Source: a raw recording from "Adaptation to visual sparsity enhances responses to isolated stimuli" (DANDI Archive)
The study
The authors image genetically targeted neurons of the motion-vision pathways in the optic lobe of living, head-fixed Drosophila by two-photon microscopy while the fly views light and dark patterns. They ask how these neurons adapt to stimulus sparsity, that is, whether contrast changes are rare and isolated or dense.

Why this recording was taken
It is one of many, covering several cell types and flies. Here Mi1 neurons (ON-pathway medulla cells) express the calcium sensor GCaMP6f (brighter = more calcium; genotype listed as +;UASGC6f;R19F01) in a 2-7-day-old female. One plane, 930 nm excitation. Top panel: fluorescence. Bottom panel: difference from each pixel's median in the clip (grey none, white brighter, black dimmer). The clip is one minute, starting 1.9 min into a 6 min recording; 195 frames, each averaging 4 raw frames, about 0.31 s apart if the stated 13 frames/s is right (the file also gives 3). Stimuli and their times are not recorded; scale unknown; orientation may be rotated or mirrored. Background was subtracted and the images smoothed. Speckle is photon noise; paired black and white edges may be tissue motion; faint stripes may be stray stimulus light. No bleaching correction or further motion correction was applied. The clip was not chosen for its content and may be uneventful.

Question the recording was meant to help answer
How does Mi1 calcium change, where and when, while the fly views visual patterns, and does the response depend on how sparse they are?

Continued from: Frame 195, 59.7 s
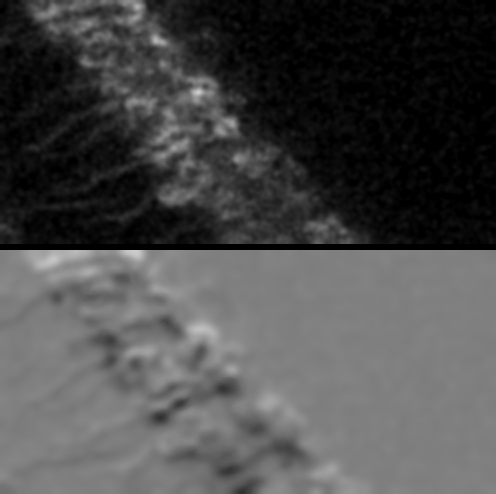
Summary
Mi1 neurons carry light-increment signals column by column through the medulla. From other work, increments relieve L1's glutamatergic inhibition, Mi1 depolarizes and its terminals excite T4. Here GCaMP6f shows two styles of activity. Until about 22.5 s, neighbouring columns mostly rise and fall separately and strongly, with nearly layer-wide rises at 4.0-4.3, 8.9 and 15.4 s. A narrow central strip rose from 16.6 s, its neighbours joined by 20.6 s, and the columns just above it reached about twice their median. From about 23 to 52 s the layer rises and falls largely in step, with smaller, shorter rises, except for strong local peaks in the lowest columns (28.3 and 50.5 s) and repeated upper-middle responses (25.5, 27.4, 30.5-31.7, 35.4 and 46.5 s). Shared lows came at 24.3, 28.9, 32.9, 44.3, 48.6 and 53.2 s. After 53 s separate responses returned. Stray-light stripes strengthen at about 22.5 s and weaken after 52.6 s, so the stimulus probably changed at both times. The tissue shifted at 49.5-50.2 s, so late levels are unreliable.

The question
The movie answers this partly. It shows where and when Mi1 calcium changes: in column-like groups across much of the layer's depth, rising within about 0.3-0.6 s or building over one to two seconds. It also shows that the spatial pattern changes within one fly. The mean correlation between six groups along the layer goes from 0.43 before 23 s to 0.80 between 24 and 49 s, and between the two ends from 0.03 to 0.81. After 53 s the mean is 0.34. Episodes above 20% last a median of 0.9 s in the first period and 0.3 s in the middle one. A denser or broader pattern in the middle, alone or with adaptation, would produce this, but which pattern was shown is not recorded, so whether sparsity alters the response is not answered. Responses after quiet periods (45.5 and 50.5 s) coincide with sharper focus or displacement and cannot measure gain.

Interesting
1. The central strip stays raised for about six seconds (16.9-23.1 s). In other work, Mi1 calcium during a 5 s full-field light step peaks and decays to a plateau within 2 s (PMC6845231), and Mi1 shows strong, almost instantaneous contrast adaptation (reviewed in PMC8967382). The strip instead builds and is boosted again at 20.6 s, so repeated local ON drive is likelier than weak adaptation. Confidence is high in the long signal, low in its cause. Single-column steps and flash trains of varied density would test it.

2. Activity switches from local to shared and back about 30 s later, with the stray-light stripes. Another Mi1 recording also has its strongest stripes during one block of rhythmic layer-wide activity, so they probably mark stimulus blocks. Confidence is moderate in a stimulus change, low in its nature. Stimulus logs would settle it.

3. The whole layer, neurites included, drops by 32.9 s and recovers most of it within 0.6 s, without displacement. This could be widespread darkening, shared suppression or behavioural state. Confidence is moderate, and low for the lows at 44.3 and 48.6 s, where defocus contributes. A calcium-insensitive red marker, stimulus logs and tracked fly movement would separate these.

